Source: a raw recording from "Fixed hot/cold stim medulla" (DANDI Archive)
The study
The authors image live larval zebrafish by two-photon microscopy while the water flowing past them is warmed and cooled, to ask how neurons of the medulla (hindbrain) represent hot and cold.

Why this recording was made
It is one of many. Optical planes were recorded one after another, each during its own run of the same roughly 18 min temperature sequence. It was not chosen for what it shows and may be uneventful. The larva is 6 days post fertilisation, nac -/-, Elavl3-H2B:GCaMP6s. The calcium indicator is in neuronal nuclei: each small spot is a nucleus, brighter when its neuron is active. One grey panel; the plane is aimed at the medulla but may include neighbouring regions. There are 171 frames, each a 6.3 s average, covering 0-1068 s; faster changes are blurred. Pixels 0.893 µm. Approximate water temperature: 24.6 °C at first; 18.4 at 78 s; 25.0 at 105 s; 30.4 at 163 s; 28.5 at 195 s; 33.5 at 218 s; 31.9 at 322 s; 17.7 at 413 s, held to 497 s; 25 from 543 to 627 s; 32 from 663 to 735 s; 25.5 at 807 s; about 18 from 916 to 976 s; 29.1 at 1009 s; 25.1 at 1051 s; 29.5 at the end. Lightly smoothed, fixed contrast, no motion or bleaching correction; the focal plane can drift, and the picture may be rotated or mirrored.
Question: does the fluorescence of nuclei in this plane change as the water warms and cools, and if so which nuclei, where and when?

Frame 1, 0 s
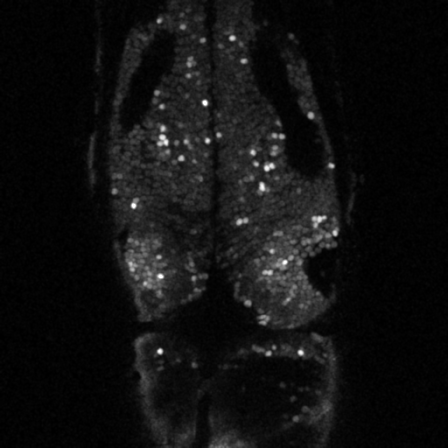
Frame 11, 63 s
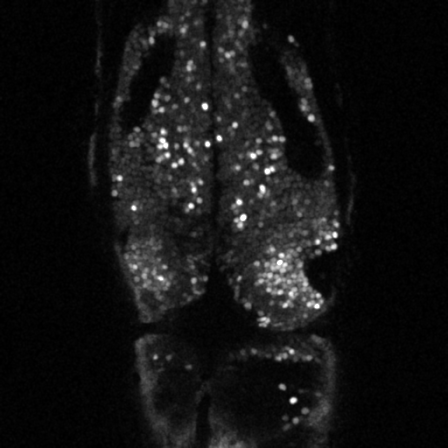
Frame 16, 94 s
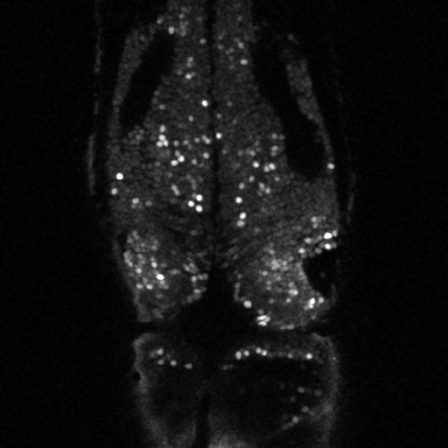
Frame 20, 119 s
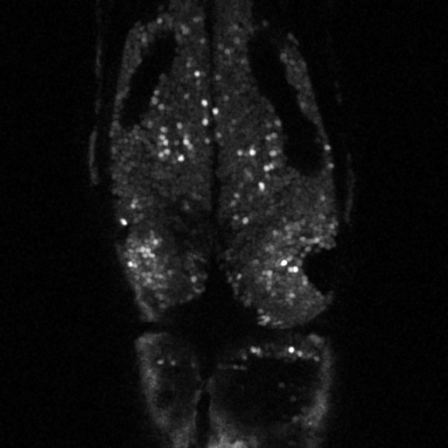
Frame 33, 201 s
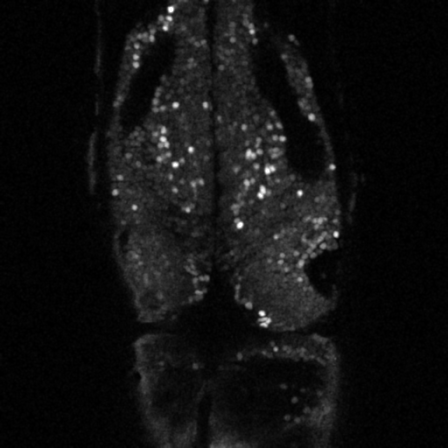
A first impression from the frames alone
Cells with apparently different temperature preferences sit within a few nuclear diameters. Seen: at about the same place, a cold group is bright at 402-515 s and 905-986 s. The end of the heat chain is bright at 653-729 s in a position between the cold cells. Another nearby cell is bright at 0-25 s, strengthens through the 25 °C hold (578-635 s), and is bright at 1037 s near 26-27 °C. That last cell is not evident at 427-484 s, and only weak at 854-880 s. Inference: this may be a local mix of cold-, heat- and mild-temperature-preferring neurons, which could compare temperatures locally. Alternatively one cell may respond at both extremes. Positions were judged by eye against neighbours.

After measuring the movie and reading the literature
Unlike temperature-responsive neurons meet at one hindbrain spot
At one spot about 8 micrometres across in a larval zebrafish hindbrain, separate nuclei are active in cold water, in heat and at mild temperatures (the last depending on recent history), but hot- and cold-preferring nuclei are neighbours less often than chance in 4 of 5 movies tested, and nothing shows that they compare temperatures.

The first reader saw cold, heat and mild-temperature cells at one place beside the midline. After local registration the observation holds, at this one site. Within about 8 µm there are at least five positions. N1 is bright only in cold. C2 is also cold-only, strongest as cold arrives. Two belong to the end of the heat chain. The fifth, M, is dark at 18 °C and through most of the 29-33 °C periods, and bright at the start, after rewarming, late in the 25 °C hold and at the end. Drift cannot make these one nucleus: one nucleus at the H1/C2 site fits much worse than two, and spacing stays fixed.

Two labels need correcting. H1, the heat-chain end, is not heat only: the same position is as bright in sustained cold as in heat, and quiet in the 25 °C hold. Whether this is one neuron is open. Its cold and heat peaks are 1.4 px apart, the texture suggests slightly different focus, and depth was not sampled. Of 17 both-extremes cells flagged in five movies, 7 have co-located peaks; all 5 in fish 76, including a left-right pair, do not. M is not a 25 °C thermometer: it stays dark on 2 of 2 passes through 25 °C out of heat, and is bright at 29 °C near the end. Similar mild-after-cold cells are rare, 14 of 3637 in six movies, more than a time-shift null but no more than the reverse pattern, 16 of 3637, nearly all in one plane. M also differs in being bright before any cold.

Does the mixture mean local comparison? The measurements go against a general rule. Cold and heat nuclei within 11 µm are fewer than label shuffling predicts in 4 of 5 movies, and the mirror-side group is purely cold. The site is best seen as a border where mainly separate groups touch. Connectivity, behaviour and cause are untested. Averaging 15 raw frames, smoothing and clipping could merge H1 with C2 and flatten N1, but could not create separate positions or M's cycles.

The dataset record reports no cell results and no source paper was found. Intermixed cool, warm and broadly tuned neurons are known in mouse insular cortex (PMC9946826), and thermal computations of differing complexity are generally intermingled in the zebrafish brain (PMC10310322). What remains new is the medulla setting and a sparse, history-dependent mild pattern, best tested by volumetric imaging with rising and falling temperature staircases and tail recording.

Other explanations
1. All one nucleus moved by drift: rejected (about 2%). M, N1 and the H1 site are lit at fixed spacing, sometimes together; one nucleus at H1/C2 fits badly. 
2. Focal change exchanging stacked nuclei: for H1, about 40% (and the 1.4 px separation). For M, about 10%: 0-25 s and 207-232 s textures correlate at 0.83 while M goes from 223 to 6; but M-on frames correlate only 0.62-0.77 with M-off neutral frames, so focus is not fully excluded. 
3. Designed local comparator: about 3%. No connectivity or behaviour, one site, no mirror copy, unlike neighbours below chance. 
4. M follows internal state, swimming or slow recovery from inhibition by extremes: about 45%. For: dark at 25 °C out of heat, bright at 29 °C near the end. Against: M-like cells in other planes show the post-cold pattern too, and more than a time-shift null. No tail record. 
5. Processing: each frame averages 15 raw frames (6.3 s), with smoothing, downsizing and 8-bit clipping. This can merge H1 and C2, hide fast alternation, and clips N1 in cold. It cannot create separate positions or M's on-off cycles. Bleaching does not explain repeated returns.

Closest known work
Nearest: PMC9946826 (opened at passages): mouse posterior insular cortex has a heterogeneous, salt-and-pepper-like arrangement of cool, warm and broadly tuned (cool and warm) neurons, with transient and sustained cool responses. Same: unlike neighbours, possible both-direction cells, transient and sustained cold responses. Differs: mammalian cortex, brief skin stimuli; the passages read describe no history-dependent mild cell. 
PMC10310322 (opened at passages): larval zebrafish thermal imaging; heating and cooling response clusters, complexity classes generally intermingled. Same: animal and modality. Differs: passages read do not describe this cluster or medulla responses from 18 to 34 °C. 
PMC12151342 (opened at passages): mixed selectivity there means temperature plus behaviour, over 3 °C. 
PMC6002751 (id from memory): not in the open collection. 
Left as new: only the zebrafish medulla setting and the sparse, history-dependent mild pattern.

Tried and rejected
Global rigid registration alone; a one-nucleus model at H1/C2. NMF gave splits that changed with component number, so position fits were used. A mirror-side copy was sought and not found. The fish 76 left-right both-extremes pair, first judged isolated, failed co-location: peaks 2.2 and 5.0 px apart, and is withdrawn. My earlier statement that no M-like cells exist elsewhere was wrong: correlation and a strict classifier had missed or left unexamined three in fish 95 plane 13, which a check shows to be similar. Some co-located cells in fish 91 are weak or on a bright edge (118,225) and are not relied on. The time-shift null treats cells as independent, so shared state could raise counts.

